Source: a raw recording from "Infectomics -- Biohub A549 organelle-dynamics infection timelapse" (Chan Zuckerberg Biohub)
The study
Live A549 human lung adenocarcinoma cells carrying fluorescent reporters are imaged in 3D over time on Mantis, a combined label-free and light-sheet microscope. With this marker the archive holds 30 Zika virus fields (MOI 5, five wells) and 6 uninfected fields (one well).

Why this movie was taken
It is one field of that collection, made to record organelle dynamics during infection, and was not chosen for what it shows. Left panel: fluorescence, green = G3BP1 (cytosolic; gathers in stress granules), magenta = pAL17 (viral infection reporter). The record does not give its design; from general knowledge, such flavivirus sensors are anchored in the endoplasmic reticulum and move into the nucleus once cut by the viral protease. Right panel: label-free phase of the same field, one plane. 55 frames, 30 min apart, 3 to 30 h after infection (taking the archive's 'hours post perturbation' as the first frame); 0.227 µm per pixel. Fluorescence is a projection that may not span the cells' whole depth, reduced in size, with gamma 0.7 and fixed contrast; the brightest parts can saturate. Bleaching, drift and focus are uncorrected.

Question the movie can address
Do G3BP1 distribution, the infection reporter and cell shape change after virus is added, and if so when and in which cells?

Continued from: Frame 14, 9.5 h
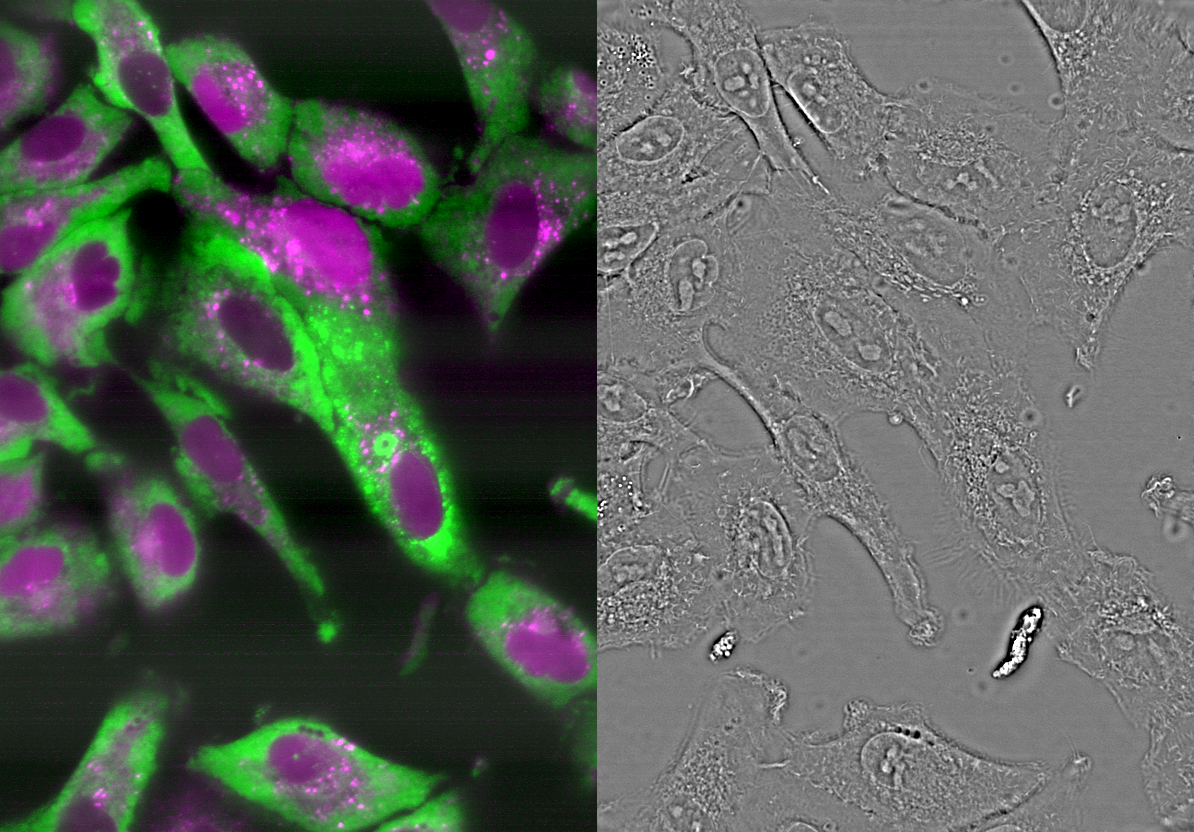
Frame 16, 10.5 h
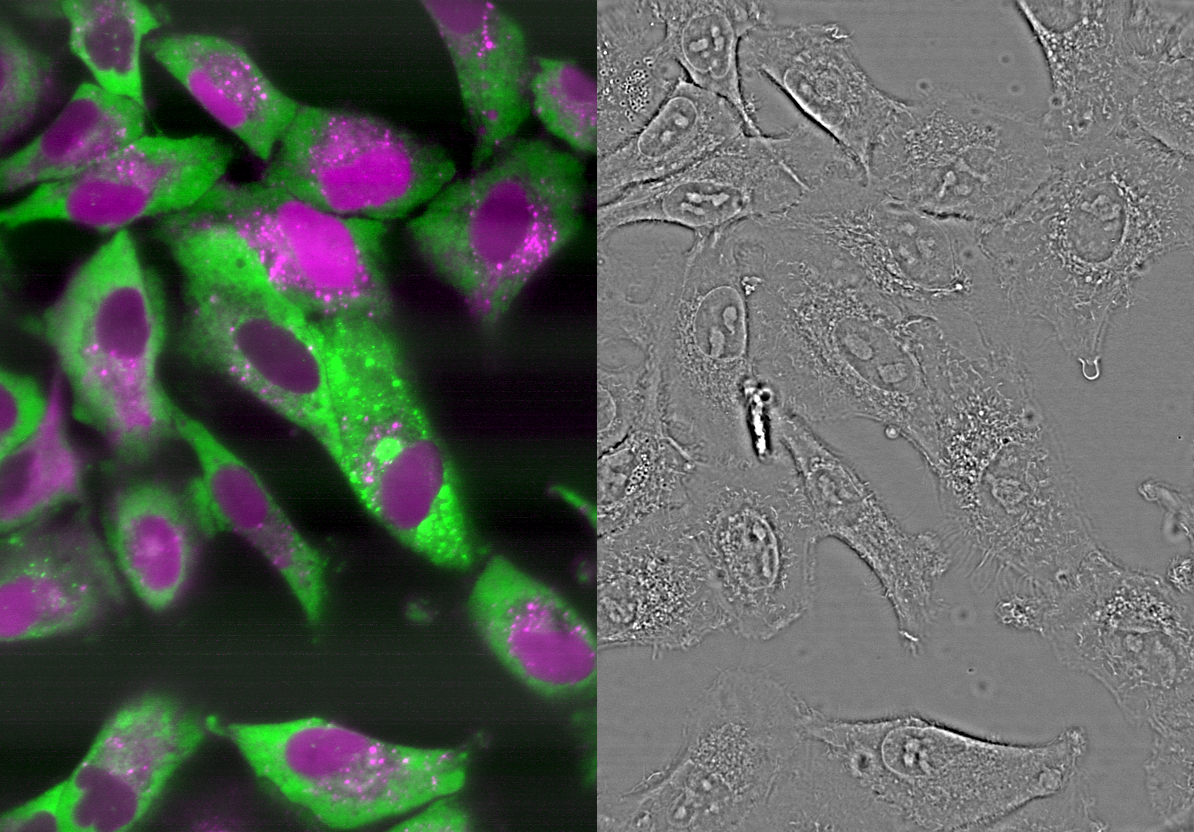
The stress-granule response strengthens in the G3BP1-rich cell and starts in a second cell. In the first, fine puncta become larger, more distinct granules by 10 h and remain at 10.5 h, with duller cytoplasm between some of them. That fits condensates growing or fusing as they draw G3BP1 from the cytosol, and persistence over an hour makes ruffles an unlikely explanation. The ring beside the nucleus closes into a nearly solid body; it may be a large condensate, or G3BP1 gathered at viral replication sites, where it meets double-stranded RNA in Zika-infected Huh7 cells (PMC6613768). The outer lower-left daughter gains scattered puncta by 10 h, while its sister stays diffuse. Its nuclear reporter had also risen beforehand.

Reporter keeps moving into nuclei elsewhere: both upper-right daughters brighten further, and the nuclei of the lowest cell and the lower-right-edge cell rise above their cytoplasm, as expected if protease is accumulating.

The cell with the lobed nucleus elongates by 10 h, and its nucleus becomes a smooth oval by 10.5 h, supporting reversible cytoskeletal deformation. The migrating spindle-shaped cell loses its long rear attachment and its bright ruffled tip, while the lowest cell clears its vacuoles.

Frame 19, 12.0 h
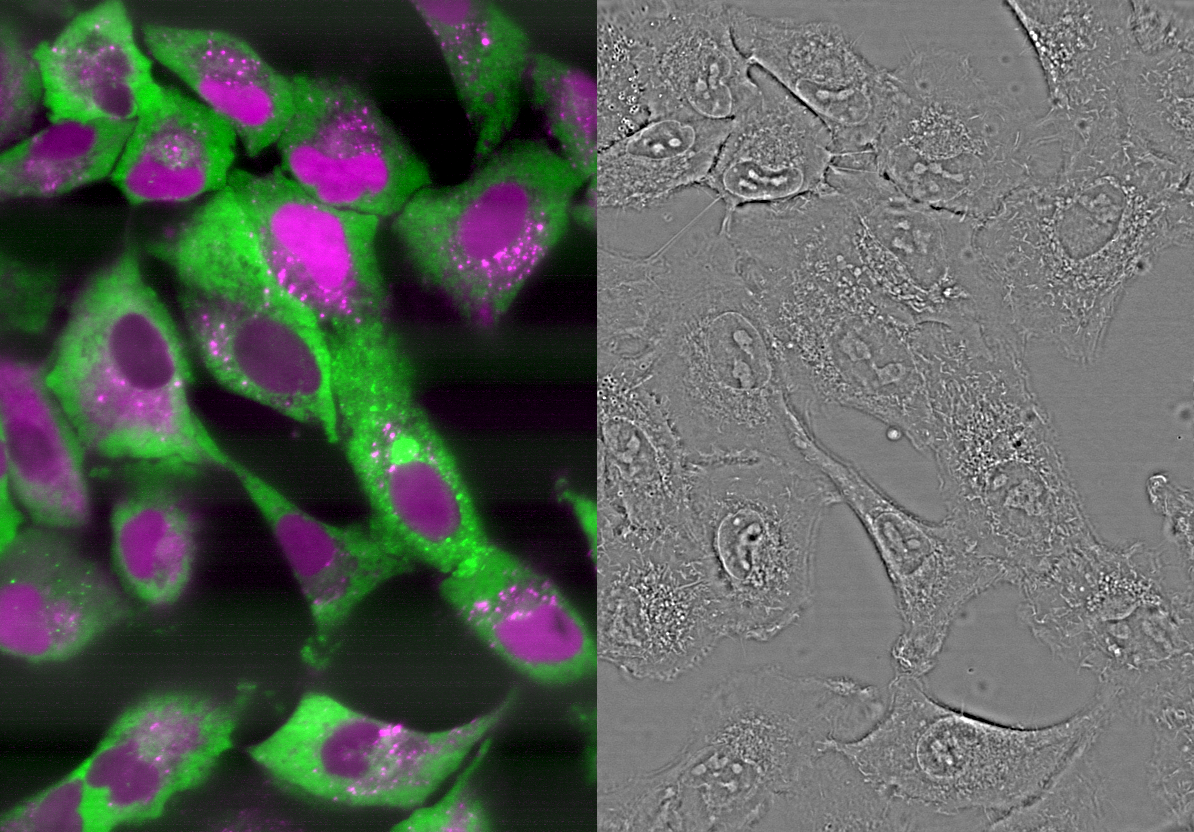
Nuclear reporter has now risen across much of the field, the clearest sign so far of viral protease. The lower upper-right daughter is brightest, the broad cell to its right has doubled since 10 h, and most measurable nuclei exceed their cytoplasm, often well over 1.5-fold. Uninfected nuclei stay below theirs at this time. The spread is uneven, as asynchronous infection would give.

The G3BP1-rich cell is partly reversing its stress-granule response. Its larger granules become fewer from 11 h, leaving mostly fine puncta in duller cytoplasm by 12 h, while its reporter stays high. Dissolution as mRNA re-enters translation is plausible, viral suppression is possible, and spreading could also dim granules. The body beside the nucleus persists, compact and round.

A spindle-shaped cell in the upper left group retracts its long process, leaving thin retraction fibres by 12 h. Its nucleus becomes kidney-shaped around clustered reporter without gaining nuclear signal, so Golgi crowding or cytoskeletal force probably bends it. The nucleus of the cell below also indents beside its cluster but is reporter-rich; there a Zika replication compartment, which forms beside the nucleus (PMC13517270), could contribute. The central migrating cell stretches a thin tail while broadening its front.

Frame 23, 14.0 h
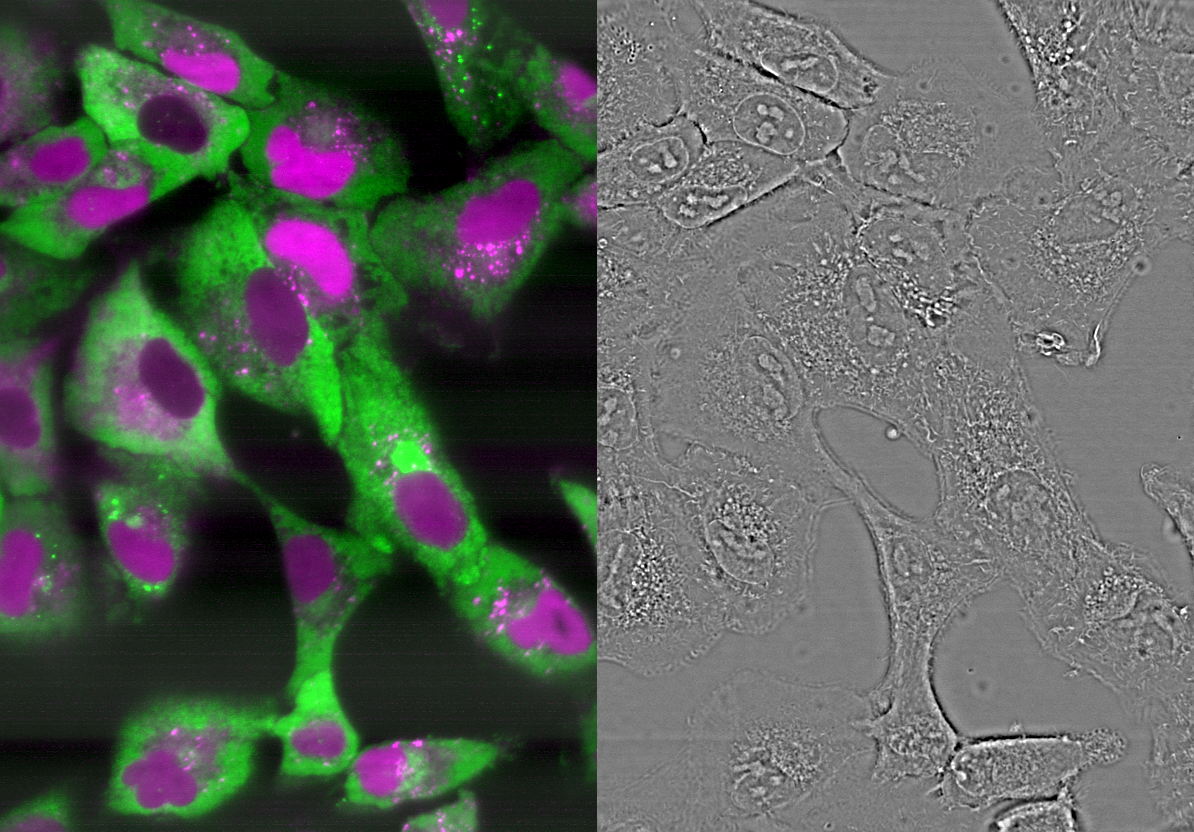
Stress-granule-like assemblies spread to new cells as the G3BP1-rich cell loses its own. A cell at the upper-right edge shows discrete G3BP1 puncta by 12.5 h, which enlarge by 13 h and look smaller at 14 h. The inner lower-left daughter gains puncta by 13 h, about three hours after its sister, which still carries them. The cytoplasm of the G3BP1-rich cell meanwhile smooths, fitting granule dissolution, while its juxtanuclear body persists. Sisters responding hours apart suggest each cell crosses a translation-stress threshold independently. Both sisters' nuclear reporter rose before their puncta, so PKR sensing of viral RNA is plausible, though the trigger itself is not reported.

The lowest cell divides, rounding by 12.5 h, furrowing by 13 h and yielding two spreading daughters by 13.5 h. Its nuclear reporter had already climbed by 11 h and both daughters' nuclei carry it, so a cell with apparent protease activity can still complete mitosis. The central migrating cell's tip reaches one of them. The nucleus of the lower upper-right daughter becomes kidney-shaped beside clustered reporter and phase-dense granules, probably indented by crowded organelles or a replication compartment; its strong reporter was already present.

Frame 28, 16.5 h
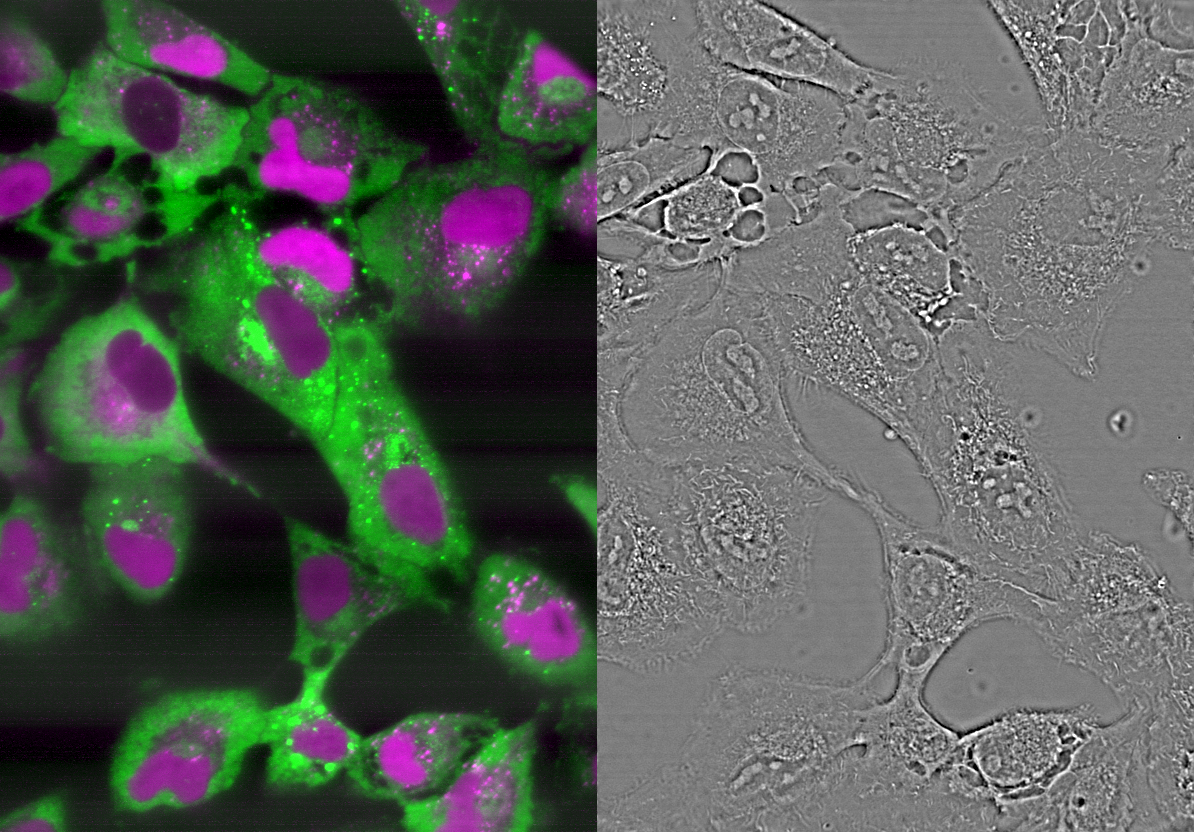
The stress-granule-like response now recurs and spreads. The central cell beside the strong-reporter nucleus turns finely granular at 14.5 h, has distinct G3BP1 puncta by 15 h, and by 15.5 h builds a body beside its nucleus that grows as its scattered puncta thin out, as if condensates fuse or are carried inward. Its nuclear reporter had about doubled over the preceding six hours, so here too apparent cleavage precedes condensation. The G3BP1-rich cell regains puncta by 15.5 h, while its own body shrinks at 16 h and is fragmented by 16.5 h, so even that long-lived body is dynamic. Cycles of assembly and release fit fluctuating translation arrest, perhaps through PKR.

A left-group cell with a reporter-rich nucleus contracts from 14.5 h and gains large G3BP1-free vacuoles, while its nucleus curves round a reporter-containing cluster. Smaller vacuoles appear in lower cells by 16 h. In other work Zika drives ER-derived vacuolation and paraptosis-like death (PMC6971992), but macropinosomes or gaps between retracting strands remain possible. An upper-right-edge nucleus also becomes a crescent while its reporter climbs, as a replication compartment beside it might cause, without proving it.

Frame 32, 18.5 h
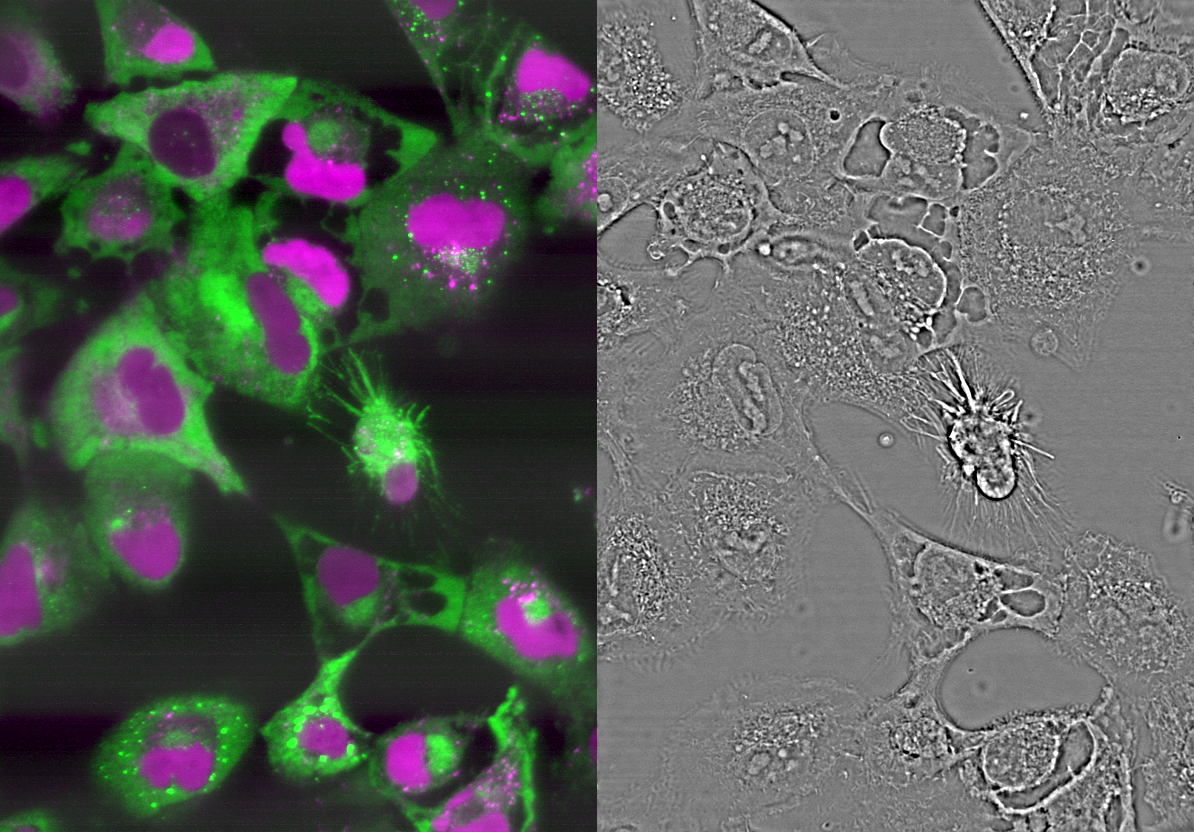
The long G3BP1-rich cell collapses abruptly, probably dying. Its puncta fade by 17.5 to 18 h while it is still spread; by 18.5 h it is a small, phase-bright body on radiating retraction fibres, with a shrunken but intact nucleus at one end. Mitotic rounding would not leave such a nucleus, so apoptosis or another contractile death is more likely. Its nucleus has held raised reporter, several times its cytoplasm, for about six hours, so an infection-driven death is plausible, though the movie does not report its cause.

The central cell's scattered puncta also dissolve, and its juxtanuclear body loosens into a haze, consistent with G3BP1 returning to the cytosol. The broad cell to its upper right gains puncta by 17 h, which later gather beside its increasingly indented nucleus, as its already strong nuclear reporter rises further. The cell with the crescent nucleus also becomes punctate by 17.5 h, and a lower-left cell switches from diffuse to punctate within the last half hour. The triangular left cell's nuclear reporter begins to rise by 18.5 h with its G3BP1 still diffuse.

Large vacuoles now flank an upper strong-reporter nucleus, while those of the left-group cell shrink, so vacuolation remains partly reversible.

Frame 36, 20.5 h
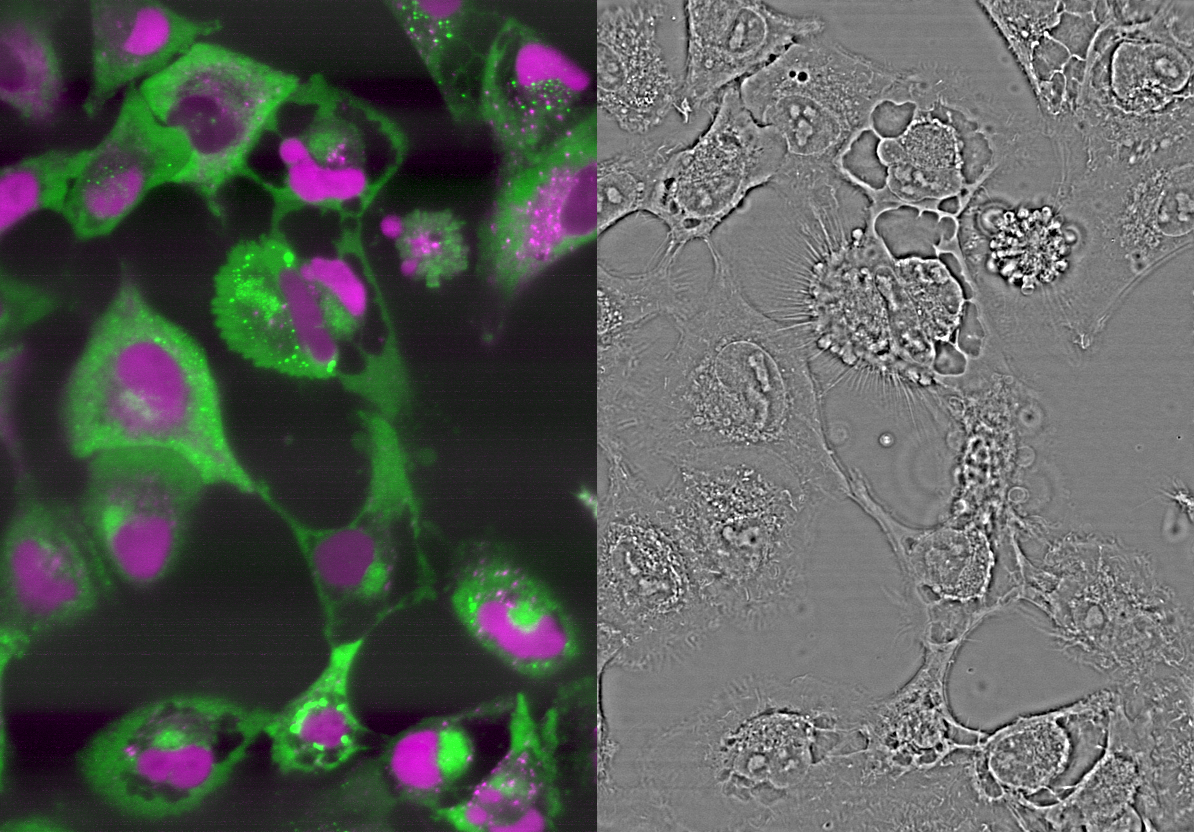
Two cells have now collapsed or died, and a third may be starting. The collapsed G3BP1-rich cell re-extends briefly as a ragged body at 19 h, then by 19.5 h balloons into blebs and loses most of its G3BP1 and nuclear reporter. Leakage through a ruptured membrane is likely, so this death ends lytically, perhaps after apoptosis.

The broad cell with strong nuclear reporter is still spread at 19.5 h but a blebbing knot by 20 h. By 20.5 h its large nucleus is gone, leaving small reporter-rich bodies, probably apoptotic fragments. Both cells had reporter-positive nuclei and granules hours before they failed, which makes infection-driven death plausible.

The central cell rebuilds G3BP1 granules by 19.5 h, then contracts onto retraction fibres by 20.5 h, its granules still present. The lower-left cell loses most puncta and gains G3BP1-free vacuoles around its nucleus. The large triangular left cell gives the clearest order of events: its nuclear reporter has climbed steadily since about 17.5 h, a smooth G3BP1 patch appears beside its nucleus by 20 h, and fine puncta follow at 20.5 h. Stress is thus still spreading cell by cell, behind apparent cleavage.

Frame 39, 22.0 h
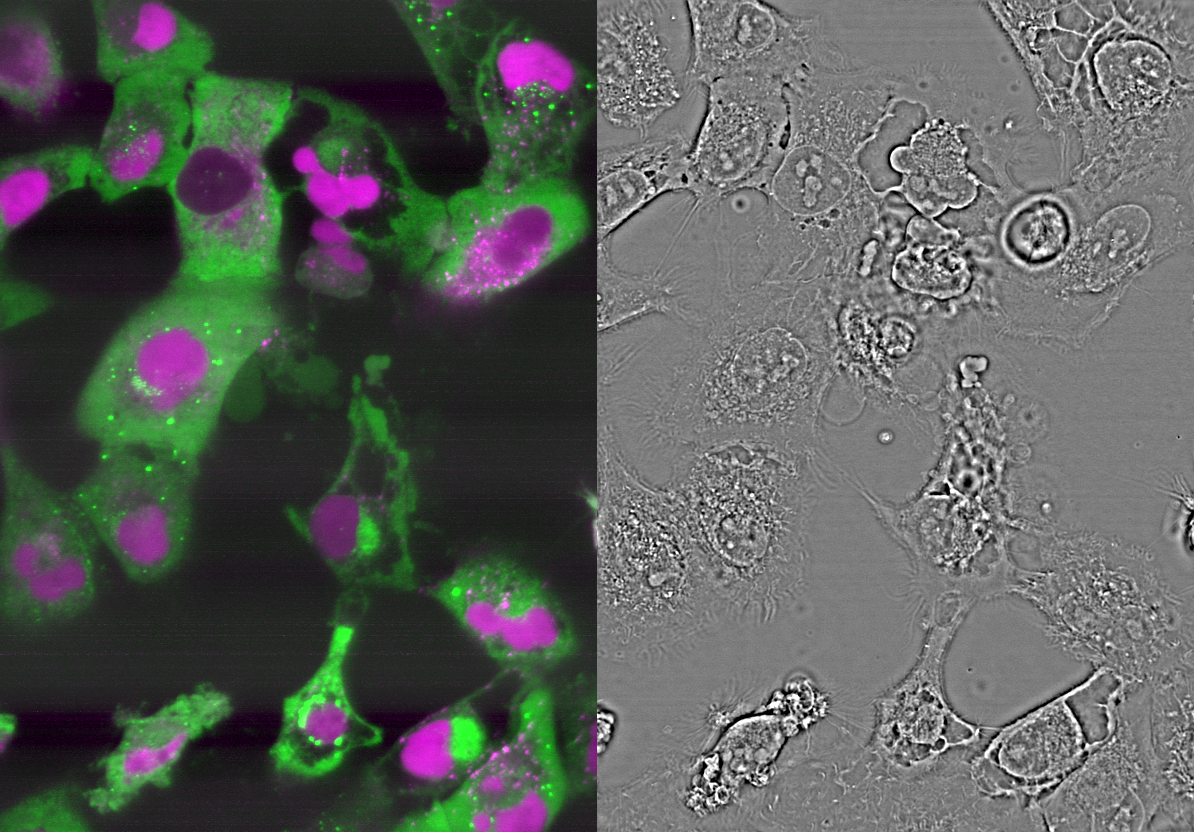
Cell death is accelerating, with a clearer link to the infection reporter. The contracted central cell bursts into pale blebs by 21 h, losing its granules, most G3BP1 and its nuclear reporter together, so its membrane probably ruptured. Its neighbour, whose strong-reporter nucleus curves round a G3BP1-containing area, shrinks its vacuoles and re-spreads by 21.5 h, but by 22 h it is a pale remnant with two small nuclear pieces. Vacuole loss therefore need not mean recovery. The vacuolated lower-left cell blebs at 21 h, contracts onto fibres by 21.5 h and is ragged by 22 h, probably dying too. The earlier apoptotic knot becomes a smooth, faint sphere, consistent with secondary lysis.

The triangular left cell's fine puncta become distinct granules by 21.5 h as its nuclear reporter keeps rising, and its lower neighbour gains some. The cell above stays diffuse and spread, clearing two small vacuoles seen at 21.5 h; its nuclear reporter has not risen since it was first measurable and matches uninfected cells. The cells that failed differ in brightness, but each had far more reporter in the nucleus than in the cytoplasm, so a dim nucleus can reflect low reporter expression rather than absence of cleavage.

